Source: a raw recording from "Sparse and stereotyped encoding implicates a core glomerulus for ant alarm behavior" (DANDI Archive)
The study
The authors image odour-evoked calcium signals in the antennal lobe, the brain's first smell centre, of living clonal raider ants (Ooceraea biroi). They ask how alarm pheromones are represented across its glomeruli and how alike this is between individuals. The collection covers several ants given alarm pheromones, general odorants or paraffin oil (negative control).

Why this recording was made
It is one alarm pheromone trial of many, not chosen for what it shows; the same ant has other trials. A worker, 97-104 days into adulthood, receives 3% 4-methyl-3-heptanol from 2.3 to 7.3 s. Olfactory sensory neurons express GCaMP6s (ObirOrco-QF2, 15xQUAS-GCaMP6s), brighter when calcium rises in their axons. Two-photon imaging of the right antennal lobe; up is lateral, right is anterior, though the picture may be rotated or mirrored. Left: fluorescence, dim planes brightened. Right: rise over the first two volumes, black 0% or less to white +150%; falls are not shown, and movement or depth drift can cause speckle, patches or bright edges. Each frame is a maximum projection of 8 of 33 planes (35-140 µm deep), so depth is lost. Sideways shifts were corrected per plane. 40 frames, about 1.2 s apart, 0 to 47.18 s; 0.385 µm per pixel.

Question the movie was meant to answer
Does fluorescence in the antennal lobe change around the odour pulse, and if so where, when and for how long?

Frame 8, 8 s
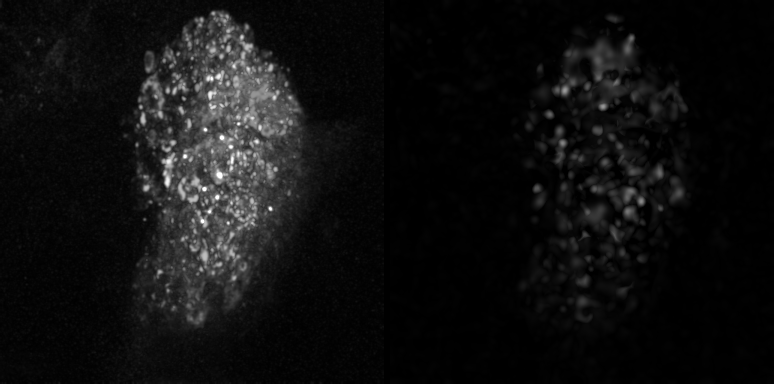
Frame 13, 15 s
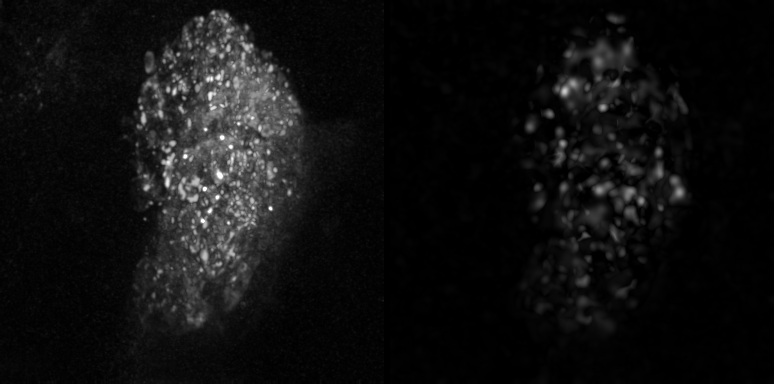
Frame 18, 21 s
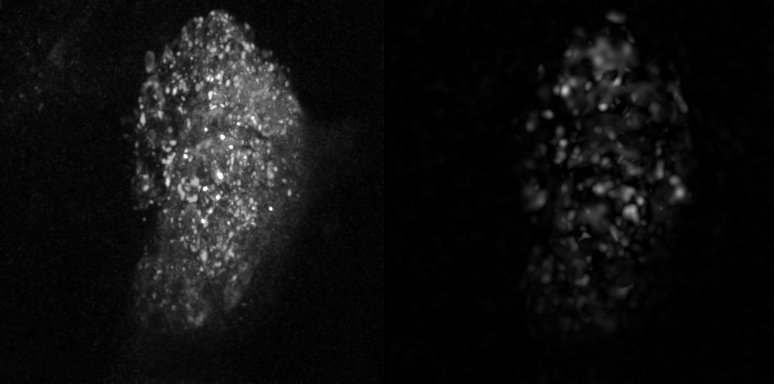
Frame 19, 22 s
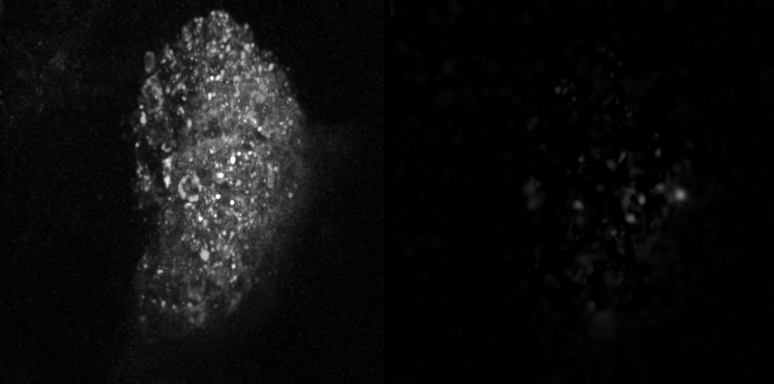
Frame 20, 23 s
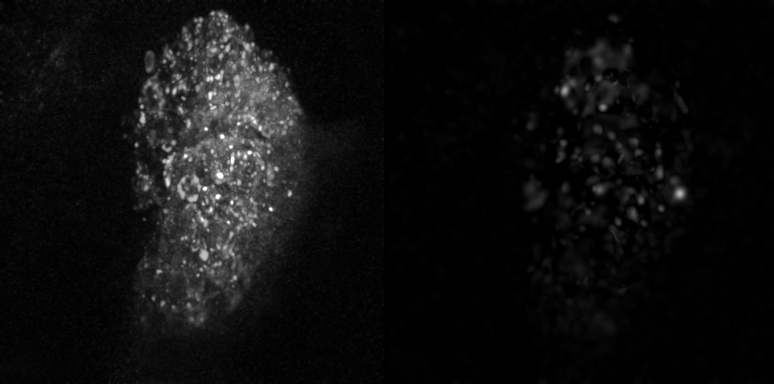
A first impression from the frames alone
Small terminal cluster responds late and stays raised for about 40 s, outlasting every movement step. Frames: the site is at baseline at 5 s, brightens from 7-8 s, is strongest about 16-23 s, remains the strongest rise when most other rises vanish at 22 s and 36 s, and ends well below its peak. My notes record a similar rise in this ant's repeat trial and none with the related ketone. Known: odour binding should raise calcium in axons sharing a receptor. Inference: this is an odour-driven response that far outlasts a 5 s pulse, from tight ligand binding, prolonged firing, trapped odour or slow calcium clearance. The bright core is smaller than a typical glomerular patch, so perhaps only part of a glomerulus is seen or active.

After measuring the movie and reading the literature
Alarm alcohol evokes long-lasting signal in one spot
In one ant, in 2 of 2 trials, a spot about 4 micrometres wide in the smell centre lights up 5-7 seconds after a 3% alarm alcohol starts and is still raised 40 seconds later, while no rise was seen there in the one trial with the related ketone; whether the odour itself causes it was not tested against the solvent alone, and why it lasts is unknown.

What is missing comes first. No paraffin oil trial was supplied, the evidence for this site comes from one ant, and only a maximum over 8 of 33 planes can be seen. Odour causation is therefore inferred, and mechanism is untested.

The lobe drifts in depth, and most of the speckled rise is that drift: the lobe-wide signal follows misalignment at r -0.96. One compact spot on the anterior flank behaves differently. It is at baseline until 6 s, starts to rise at 7 s, plateaus at about 70-80% between 13 and 23 s, and is at 32% at 47 s. It appears as a new bright point in fluorescence too. In 2 of 2 frames in which the tissue returns towards its starting plane, it is the brightest point of the rise panel, although another spot gains slightly more in raw fluorescence.

The ant's second heptanol trial is the strongest evidence. Within one pixel, the spot rises at about 8-10 s and stays up. Well-aligned frames read 0-3% before and 41-66% after, and no other place gains nearly as much. The projection could in principle let a granule enter a sampled plane, but this would have to happen twice, at a similar time, without a matching change in the surrounding tissue.

In the one ketone trial the spot shows 0-8%, at 16 times the dose. Cross-matching shows that this trial's plane agrees with the heptanol trials at only r 0.70-0.76, near the limit at which the spot was still detected during drift (0.74). The negative is suggestive. Two of two other ants gave no secure counterpart.

Duration gives mixed evidence. The spot stays at or above half of peak for 29 and 31 frames. Three of five ketone sites match this (27-33); two do not (14, 17). Four of four usable sites in two other ants at the same 3% dose were shorter (12-23), although drift may have cut them short. A weak patch in the same trials also fades earlier. Lingering odour, slow unbinding, prolonged firing and slow calcium clearance remain open.

The best reading is an odour response in the axons of a small or partly sampled glomerulus. The nearest paper opened, PMC11265976, describes an alcohol-responding glomerulus, PG_a, that does not respond to the ketone, first reported in the source paper, which I could not open. That this spot is PG_a is a guess. Prolonged responses to some odorants are known in flies. What might be new is only the persistence at 3% in a site of about 4 um, in one ant, 2 of 2 trials.

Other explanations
1. Bright granule drifting into focus. About 6%. For: strong drift here (lobe r falls to 0.66), and only a maximum over 8 of 33 planes is shown. Against: the site persists in realigned frames, dips during movement in the repeat (r with alignment +0.73), recurs at the same pixel.
2. Air-switch, solvent or mechanical response. About 8%. For: no paraffin trial. Against: no rise in 1 of 1 ketone trials with the same 5 s delivery, limited by its plane.
3. Spontaneous activity of one terminal. About 4%. Against: silent before the pulse and onset within about two frames in 2 of 2 trials.
4. Cause of the long duration, given an odour response: lingering odour, slow receptor unbinding or prolonged firing, slow calcium clearance. Not separable. Against uniform lingering odour alone: in both heptanol trials a patch near (318, 212) rises modestly (14-16%) and falls earlier, to 3-6% by about fr 26 in this movie. In the repeat, a spot near (290, 158) also appears briefly and is gone by about fr 12, but part of that is movement. Weaker sites could simply be less sensitive to a falling odour level.
5. Special late latency: weak. Ketone sites reach 25% of peak at fr 6-7, this site at fr 7 and 9; heptanol sites in one other ant at fr 5, 7, 8. The lab uses frames 1-5 as baseline and 9-14 for the peak.

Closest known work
PMC11265976 (opened), the nearest: same lab, species, indicator and odours; reports the alcohol-responding, ketone-unresponsive PG_a with time series at 48%, and one case of slower decline with age (3-hexanone in PG_b). Left as possibly new: a roughly 4 um site still raised 40 s after 3% heptanol, in one ant; no such claim was found in the passages read.
PMC10334690 (source paper, not openable): where PG_a was first reported, by citation.
PMC4735300 (opened): Drosophila Or42b neurons fire for minutes after a 0.5 s pulse of particular odorants; same idea of ligand-specific termination, but electrophysiology in flies.
PMC5960692 (opened): classes fly ORN-axon glomerular responses as on, off or prolonged; same kind of phenomenon, other species and odours.
PMC6038709 (opened): a sodium/calcium exchanger shapes calcium decay in fly OSNs; a candidate mechanism only.
PMC13733831 (opened; no match for the terms searched): developing ant OSN activity.

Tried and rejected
Drift as the cause: tested with alignment-matched frames and correlation with misalignment; disfavoured, not excluded without the full stack. Artefact of the rise panel alone: rejected, since the fluorescence panel shows the spot appearing. My earlier claim that the duration is ordinary because ketone sites last as long: narrowed, since it left out shorter sites and equal-dose sites. Plane mismatch in the ketone trial: tested by cross-matching frames; best r 0.70-0.76, so not settled. First peak listing in a check was invalid (8-bit overflow) and was redone in float in a check. Homologue in other heptanol ants: rec_16002363 has a flank site at (179, 249), onset fr 7, half-decay fr 24, 13% of peak at the end, at a different lobe-relative position; in rec_16004673 the site near (161, 284) is already raised at fr 3. Neither is counted. A site in rec_16004673 at (208, 236) stays high for 38 frames but is at 38% by fr 4 and looks like a movement step; not counted.

